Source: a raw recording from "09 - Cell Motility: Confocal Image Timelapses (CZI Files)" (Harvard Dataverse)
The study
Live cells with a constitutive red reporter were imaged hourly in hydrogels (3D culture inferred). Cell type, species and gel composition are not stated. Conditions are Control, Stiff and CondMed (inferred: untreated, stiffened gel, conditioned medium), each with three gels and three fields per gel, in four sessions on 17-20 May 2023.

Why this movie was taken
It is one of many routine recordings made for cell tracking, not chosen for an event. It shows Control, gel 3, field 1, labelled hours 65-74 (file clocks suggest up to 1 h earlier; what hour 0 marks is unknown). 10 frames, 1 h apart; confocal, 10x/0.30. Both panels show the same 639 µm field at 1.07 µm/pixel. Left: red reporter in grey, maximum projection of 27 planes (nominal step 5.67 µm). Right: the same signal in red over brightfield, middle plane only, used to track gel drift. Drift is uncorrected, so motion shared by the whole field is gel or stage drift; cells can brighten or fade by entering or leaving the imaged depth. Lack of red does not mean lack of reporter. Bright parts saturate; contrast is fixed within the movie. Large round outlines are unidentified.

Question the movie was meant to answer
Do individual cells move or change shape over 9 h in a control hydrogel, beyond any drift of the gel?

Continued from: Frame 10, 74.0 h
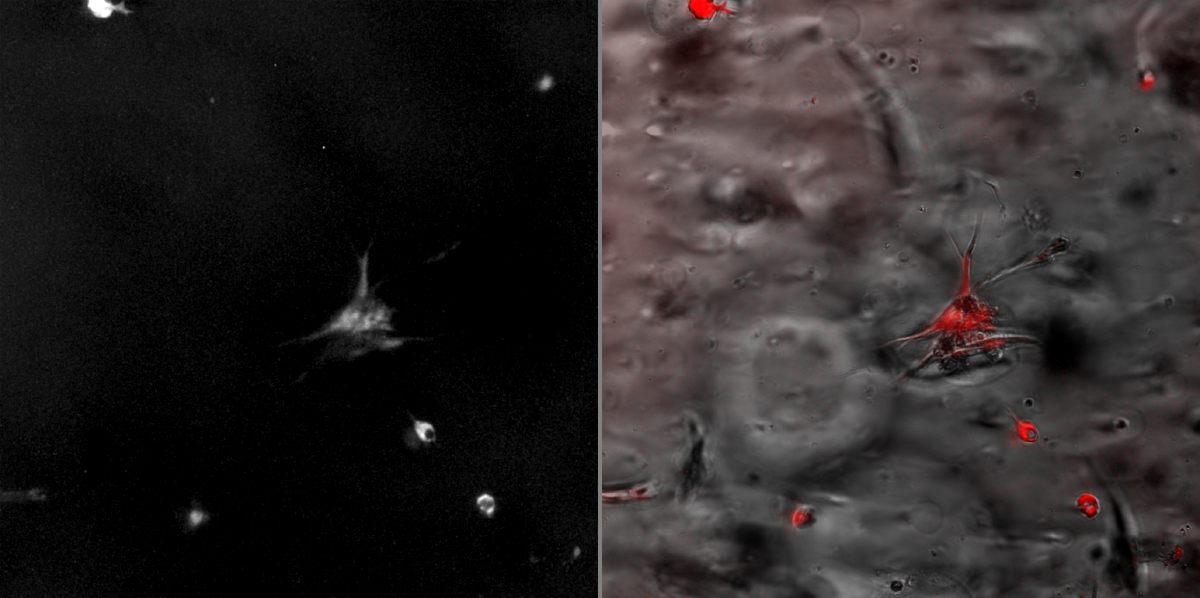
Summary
Cells that spread in a 3D gel balance actin-driven protrusion against actomyosin tension at adhesions. In collagen gels, fibroblasts extend and retract protrusions on the spot, pulling on the matrix without net locomotion [PMC2764386]. The central cells fit that picture: their bodies keep their places from 65 to 74 h while their processes change. The dark cell's bent process extended roughly 25 µm by 66 h and had drawn back by 68 h. The reporter-bright cell's taper shortened at 66 h, refilled along a persistent strand by 69 h, shortened again at 70 h and then lengthened. Its opposite stalk thinned, while the fork at that tip, present from 65 h, persisted.

Reporter in all compact cells fell by about 30% to 69-70 h and rose above its starting level by 74 h. Other fields from the session, including one from another condition, did the same, so this is a change in detection. It inflates the gains of faint processes at 71-72 h. Between 65 and 71 h, when compact cells were equally bright, the taper gained about 7-11 µm and the stalk lost about 60% of its reporter. Cytoplasm was probably redistributed among fixed processes, although tilt or depth change may contribute. The teardrop cell's tail repeatedly changed its visible length by a few micrometres. The field drifted by roughly 25-30 µm, mostly before 69 h, and sharpness changes at different times in different objects show a slow axial drift too.

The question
The movie answers this largely for sideways movement. Cells do not visibly migrate: over 9 h the central cluster and three compact cells moved together, agreeing to within about 5 µm, roughly the reading error. In two other control fields, reporter and gel texture also shifted together to within about 3 µm. Shape change is modest but supported: the bent process and taper at 65-67 h, the taper's growth at 69 h despite dimming and its retreat at 70 h at steady brightness, and the thinned stalk. The teardrop's tail changes are smaller and less certain. Vertical movement, brief cycles and slow drift-scale displacement are not excluded. A few cells cannot represent the control condition or show whether adhesion or confinement holds them.

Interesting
1. The spindle cell keeps its reporter to 66 h, then loses about half or more each hour and is almost dark by 70 h; it never recovers with the others. General dimming and ordinary bleaching explain this poorly. The dark cell's bent process and underside lose reporter at the same time, both objects blur, and an upper-corner cell appears from 70 h, so axial drift out of the imaged stack is a good candidate. Leakage through a damaged membrane remains possible. I am confident of the loss, not its cause. Inspecting every plane and adding a membrane-impermeant death dye would test it.

2. The teardrop cell shows reporter around a dim interior about 10 µm wide throughout, and a neighbouring rounded cell also has a dim interior. In the teardrop this could be a nucleus excluding the reporter, or a vacuole; its steady size fits either, and the changing tail suggests a working cytoskeleton. I am moderately sure of the pattern. Nuclear, membrane and viability dyes at higher resolution would separate these.

3. Granular or rounded structures become conspicuous along the central cluster's underside by 67 h, as the dark cell's reporter fades, and persist to 74 h. They could be vesicles, blebs or debris, or simply sharper focus. My confidence is low. Minute-scale imaging with membrane and lysosome markers, with and without myosin inhibition, would help.

